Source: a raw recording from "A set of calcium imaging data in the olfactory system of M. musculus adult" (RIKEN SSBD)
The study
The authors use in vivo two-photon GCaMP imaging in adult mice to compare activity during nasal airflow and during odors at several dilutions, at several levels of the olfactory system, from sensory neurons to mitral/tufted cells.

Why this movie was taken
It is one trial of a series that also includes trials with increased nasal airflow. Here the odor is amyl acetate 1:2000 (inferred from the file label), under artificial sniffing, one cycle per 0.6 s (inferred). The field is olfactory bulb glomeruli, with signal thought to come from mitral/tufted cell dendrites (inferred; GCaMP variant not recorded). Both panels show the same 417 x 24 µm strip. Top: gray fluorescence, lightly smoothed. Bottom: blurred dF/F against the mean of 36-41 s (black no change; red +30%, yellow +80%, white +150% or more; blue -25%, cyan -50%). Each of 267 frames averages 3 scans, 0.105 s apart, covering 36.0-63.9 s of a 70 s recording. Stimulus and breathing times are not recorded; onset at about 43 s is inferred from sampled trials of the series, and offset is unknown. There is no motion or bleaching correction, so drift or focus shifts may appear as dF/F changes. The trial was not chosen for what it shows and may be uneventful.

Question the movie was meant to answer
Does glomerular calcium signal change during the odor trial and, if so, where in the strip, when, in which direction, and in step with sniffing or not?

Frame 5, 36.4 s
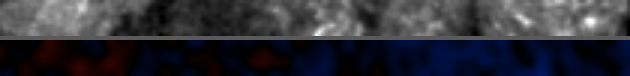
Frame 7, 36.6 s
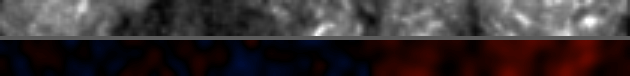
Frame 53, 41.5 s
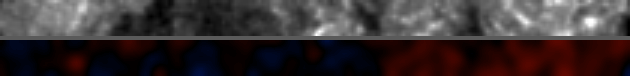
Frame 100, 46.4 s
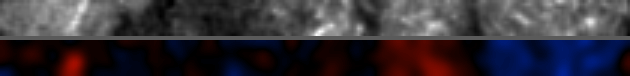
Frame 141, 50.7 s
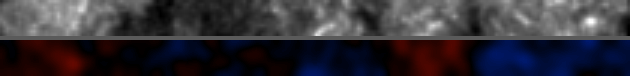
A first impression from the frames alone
Suppression comes about one sniff before any visible excitation. Seen: in the kymograph, which samples the bright spot in the outermost glomerulus, one of the strongest pre-odor high phases falls near 42.7-42.9 s. By the notes, the tuft then misses its rise near 43.3 s and falls to about -13% at 43.7 s. The inner and third tufts surge only from about 43.9 s and the opposite end from about 44.1 s. Inference: if lateral inhibition causes the fall, its source is not among the excited glomeruli seen here and must be earlier or outside the strip. Alternatives are direct reduction of sensory firing by odor, or an airflow or pressure change at valve switching that precedes odor arrival. The large preceding high phase could itself be a valve pressure pulse.

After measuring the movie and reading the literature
One glomerulus skips a sniff before others respond
In one trial, when amyl acetate was probably switched on, one patch of a mouse's smell centre skipped its usual response to a sniff about half a second before three neighbouring patches visibly brightened; whether the odor or the valve caused this was not tested.

What is missing comes first: there is no blank-valve trial, repeat or stimulus trace, so the cause is untested. This is one event in one glomerulus.

What is seen is solid. Under artificial sniffing the outermost glomerulus beats with the 0.60 s air cycle, by 16.5-27.3% in 11 of 11 cycles before the inferred odor onset. In the cycle centred on 43.31 s it fails to rise: 4.4%, the lowest of 45. The loss covers the glomerulus: 17 of 18 tiles fall below all their earlier cycles, against 0 of 10 in the third. Uneven frame sampling cannot produce it, as a constant beat would read 21.8-22.7% throughout. Three-scan averaging limits timing to about 0.1 s, far less than the lag.

The order holds. The outermost departs at 43.24 s, the third at 43.77, the inner at 43.98, the opposite end at 44.08 s, unchanged in 8 of 8 analysis settings with no false alarm before odor. Suppression leads by 0.53 s, nine-tenths of a sniff. So excitation that is detectable in those three glomeruli did not trigger it. Weaker excitation is not excluded: single-frame limits are 5 to 15%.

Several measurements go against the note or my reading. The high phase at 42.7-42.9 s is ordinary, so it suggests no pressure pulse. A dim patch brightens during the missed beat; it does not clearly lead and may be scattered light, but the strip is not silent. Inner and opposite-end glomeruli dip slightly (z -2.3, -2.6), as a weakened inhalation might cause. The late decrease occurs in the airflow trial too, so it is poor evidence for lasting odor suppression. The airflow trial's first effect, at 43.35 s, lies close to this onset, as a shared valve time would give.

I still favour odor over valve, at about 70%, mainly because the third glomerulus responds even more to airflow in the other trial and beat normally here.

How odor would do it is undecided. The nearest paper opened, PMC12236928, describes suppression by earlier-activated glomeruli, which here would lie outside the 24 um strip. PMC8059884 finds that suppressed calcium responses nearly always come with reduced glutamate, favouring weaker sensory drive. Early odor suppression is a known kind of event; what is left is a single lost airflow beat about one sniff before three neighbours respond. The probable source paper (Iwata et al. 2017, inferred) could not be opened and may show this trace.

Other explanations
1) Valve or pressure transient weakening one inhalation, about 22%. For: onset at 43.24 s is close to the airflow trial's first effect at 43.35 s, near a likely common command time; inner and opposite end dip slightly; no blank. Against: the third, more airflow-sensitive, beats normally (23.0%); 0 of 10 of its tiles lose the beat.
2) Spontaneous skipped beat, about 5%. For: one trial. Against: lowest of 45 cycles, falling at the inferred onset.
3) Focus or motion, about 3%. For: a local change at x about 75 before 42 s. Against: small rigid shifts; all 18 tiles fall while the neighbouring third does not.
4) Sampling or averaging. Rejected: 5.7 frames per cycle with a constant waveform gives 21.8-22.7% in every cycle.
5) Phase shift. Unlikely: later phase moves only about 0.03 s (0.110 to 0.14 s).
6) Inhibition from excited glomeruli inside the strip. Not fully excluded: excitation below the detection limits, or the dim patch, whose rise overlaps. But it does not lead and also rises in the airflow trial (six-frame +5.1), so it may be scattered or out-of-focus light.

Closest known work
Nearest opened: PMC12236928 (passages read): mitral/tufted cells of later-activated glomeruli show mostly inhibitory responses early in odor delivery, and earlier-activated glomeruli suppress them; responsiveness falls after about 30 ms, suppression lasts over 180 ms. Same: early suppression attributed to earlier-activated glomeruli elsewhere. Differs: within one sniff, with excited input. Left as new: only that an airflow-driven beat was lost about one sniff before detectable excitation of three neighbours, once.
PMC8059884 (passages read): suppressive mitral/tufted calcium responses are nearly always accompanied by reduced glutamate. Supports reduced input rather than lateral inhibition; no one-sniff lead in passages read.
PMC6597857 (passages read): inhalation-linked suppression under artificial inhalation, 9% of mitral and 2% of superficial tufted responses; some suppressed by clean air alone. Slower inhalation, no onset-sniff comparison.
PMC11908152 (passages read): mitral/tufted glomeruli suppressed by odor, modelled by interglomerular inhibition. Concentration dependence, not timing.
PMC7335155 (passages read): inhibitory odor responses in sensory neurons, more easily seen in glomeruli. Sensory axons, mixtures.
PMC13116878 (passages read): airflow-driven basal activity and 'inhibited glomeruli'. Slow basal map.
PMC3027679 (not opened, abstract only): nasal flow rate reshapes bulbar odor response in rat.

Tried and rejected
Pressure pulse at 42.7-42.9 s: within the pre-odor range. Strong global loss of airflow: the third beats normally. Motion, saturation, clipping: checks. Sampling alias: a check. Phase slip: a check. Dependence of onset order on baseline end or harmonics: none in 8 settings. Excitation leading suppression anywhere in the strip: searched in 30-px columns; the dim patch overlaps (z 2.7 at 43.14-43.35 s against -5.9 in the outermost glomerulus). Weak columns near z 3 are not decisive, because opposite-half columns reach 3.1-3.7 in the airflow trial (five-frame window). Lasting suppression as proof of odor: weakened, because the late decrease occurs in both trials.

